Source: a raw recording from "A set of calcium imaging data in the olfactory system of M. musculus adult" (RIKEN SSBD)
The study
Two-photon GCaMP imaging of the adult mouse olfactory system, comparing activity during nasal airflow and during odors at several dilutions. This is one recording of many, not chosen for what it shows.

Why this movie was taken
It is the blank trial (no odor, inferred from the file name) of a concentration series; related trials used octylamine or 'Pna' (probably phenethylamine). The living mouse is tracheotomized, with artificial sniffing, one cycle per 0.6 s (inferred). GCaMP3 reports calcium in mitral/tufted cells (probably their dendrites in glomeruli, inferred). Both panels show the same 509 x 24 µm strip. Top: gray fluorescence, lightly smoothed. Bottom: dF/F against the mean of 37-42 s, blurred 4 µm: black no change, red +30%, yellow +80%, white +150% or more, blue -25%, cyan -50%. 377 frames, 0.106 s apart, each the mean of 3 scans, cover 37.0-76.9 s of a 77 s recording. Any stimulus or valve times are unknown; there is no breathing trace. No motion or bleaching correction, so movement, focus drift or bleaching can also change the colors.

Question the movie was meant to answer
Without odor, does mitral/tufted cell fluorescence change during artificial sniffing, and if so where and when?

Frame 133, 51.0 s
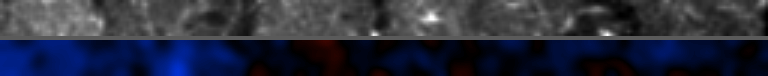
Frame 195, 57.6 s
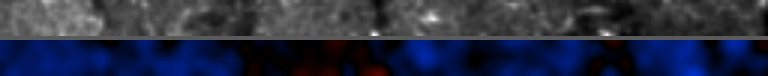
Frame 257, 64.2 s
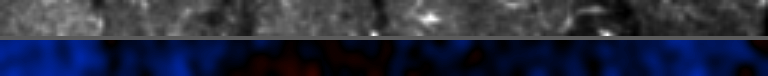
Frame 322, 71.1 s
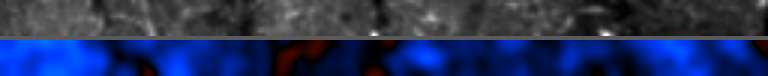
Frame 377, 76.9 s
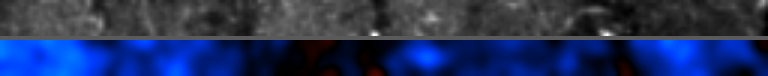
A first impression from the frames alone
Sniffing without odor probably holds up tonic calcium that drains when sniffing stops. After the last crest at 69.9 s most patches sink below their earlier troughs and stay there for about ten sniff periods (brightest neuropil about -32%, compact spot -21 to -24%, far end about -20%). The kymograph shows a single transition at the edge of the brightest neuropil, from alternating crests and troughs to a sustained floor. Clean airflow therefore probably gives two signals, a rhythm and a pedestal larger than the rhythm. Summation of slow GCaMP3 responses, tonic firing or persistent inward current could make the pedestal. If so, any 'baseline' taken during sniffing is an active state, and odor dF/F is measured against it. A focus shift when airflow stops remains the main rival.

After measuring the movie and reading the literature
Odorless sniffing lifts bulb calcium, probably by summation
In one mouse, the brightest sniff-responsive patch dimmed within about a second when the sniff rhythm ended in all five recordings, and most of the extra brightness during sniffing can be explained by overlapping slow responses to successive sniffs, with a smaller steady part not excluded.

What cannot be tested comes first. There is no airflow trace, no sniff restart, no calcium-insensitive label and no z-stack, and all five movies show one mouse. That sniffing was switched off near 70 s is inferred from the end of its rhythm.

The observation holds. In the blank, six of seven regions settle below nearly all their earlier troughs, while C, which barely cycles, does not fall. The brightest neuropil, A, does this in five of five movies (25-33%). Slow drift already present in A inflates percentages taken against 37-42 s.

A focus shift is unlikely but not excluded. Image correlation drops in the dimming patches and a fibre stands out more in all five movies, though its mean brightness does not rise. Against it, a bright landmark stays within about 6% in five of five, and the far end falls in the blank but rises in both octylamine trials. Patch D, already lowered by octylamine 1:300, does not fall again. Why the far end rises is unknown.

The reader proposed a rhythm plus a larger pedestal. The pedestal is larger than the rhythm, yet mostly does not need its own source. Within each movie step size follows rhythm amplitude (r 0.96-0.98, though neighboring strips are not independent). I then estimated how much drive persists between sniffs, with a simulation that recovers known values. Of 22 fitted series, 10 were precise enough; 9 of 10 put the steady share at 0.36 or less, so overlap of slow responses is the larger part. Against pure overlap, four of ten intervals exclude zero, including A in three of five movies; the step/rhythm ratio varies from 0.94 to 2.94; and C has a weak rhythm without any step in the blank. A minor steady signal is therefore likely in A, and one kernel does not fit every patch.

That a baseline taken during sniffing contains sniff-driven activity is supported and largely known. The nearest paper I opened, PMC3027679, found air-sensitive M/T cells mostly silent without deodorized airflow; PMC13116878 shows basal glomerular calcium falling when a nostril is plugged. The probable source, Iwata et al. 2017, could not be opened; papers citing it credit it with airflow-driven mitral responses. Whether airflow itself or trace odor drives the rhythm here cannot be told.

What remains as new is modest: in D, odor suppression comes within 0.04 of the sniff-off level in three of four odor trials and fully in one, but A never does this. Odor given with sniffing already off, and a stop and restart with a red reference label, would decide both questions.

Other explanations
(a) Focus shift when airflow stops, about 5%. FOR: image correlation across the stop drops to 0.80-0.86 in A (5 movies) and 0.76 in F of main, against 0.99-1.00 in control halves; a thin fibre near x150 gains contrast in 5 of 5 (main 1.54 to a peak of 2.21; others reach 1.44-1.81); the arc dims in 4 of 5. AGAINST: the fibre's mean brightness does not rise in any movie (main 88 to 84) while its flanks fall (56 to 44), which is unmasking; landmark x605 stays within about 6% in 5 of 5; C keeps its texture in main (0.219 to 0.218; others change by up to 12%). F falls in the blank and rises +57% and +31% in the two octylamine trials; D in octylamine 1:300 was already low and does not fall again. One common optical shift does not fit these.
(b) A separate steady signal as the LARGER part of the pedestal, about 12%. FOR: 4 of 10 usable estimates exclude zero; B in one movie is 0.70 (interval 0.02-0.79); C and F break a single kernel. AGAINST: 9 of 10 estimates are 0.36 or less.
(c) Trace odor in the air stream rather than mechanical drive: cannot tell. The blank itself changes near 55.5-61 s (spot 0.85), so its air may not be inert.
(d) Bleaching or laser/detector step, under 2%: patch-specific, exponential, opposite sign in F. 
(e) Hemodynamic or metabolic dimming, about 3%: speed and patch specificity argue against it, but it was not tested.

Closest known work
Nearest, opened: PMC3027679, tracheotomized anesthetized rat, deodorized nasal airflow ON versus OFF. 12 of 45 M/T cells were air-sensitive; with airflow OFF 75% of these had null activity, with ON 58% were respiration-locked; the slow LFP rhythm vanished without airflow. Same: odorless airflow sustains rhythm and activity. Differs: spikes and LFP, rat, no glomerular calcium or summation test. Its silence with airflow OFF also agrees with little steady drive.
PMC13116878, opened: awake mice, Twitch-2B; nostril plugging lowers basal glomerular ratio to 0.78 of control. Same: baseline partly airflow-driven. Differs: slow, not sniff-resolved; no glomerulus became silent.
PMC6597857, opened: artificial inhalation at 0.25 Hz; clean-air responses in 22 of 231 superficial tufted and 0 of 89 mitral cells. This is rarer than here; slower inhalation and single cells differ.
PMC7378796, opened: sniff-locked GCaMP6f; no sniff-stop result in the passages read.
Left as new: the patch-by-patch step/rhythm measurement in M/T calcium and the odor occlusion, both in one mouse.

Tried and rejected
Motion, saturation, bleaching, offset and frame averaging do not explain the step. Focus is weakened, not tested directly. Pure summation by one kernel everywhere was rejected: C, F and part of A and B disagree. My earlier statement that in-cycle and free decay in A match holds in main; with a better window free decay is faster in the other four (3.4-5.0 against 2.4-2.75 per s). 12 of 22 fits were too imprecise to use. Post-stop/odor map correlations in D (0.86-0.98) were dropped as strong evidence because both maps share one baseline, and A also gave 0.91 in octylamine 1:300 without reaching its floor. Positive color values were not used (linear decoding saturates). Restart: not testable. Two scripts failed (import; syntax).

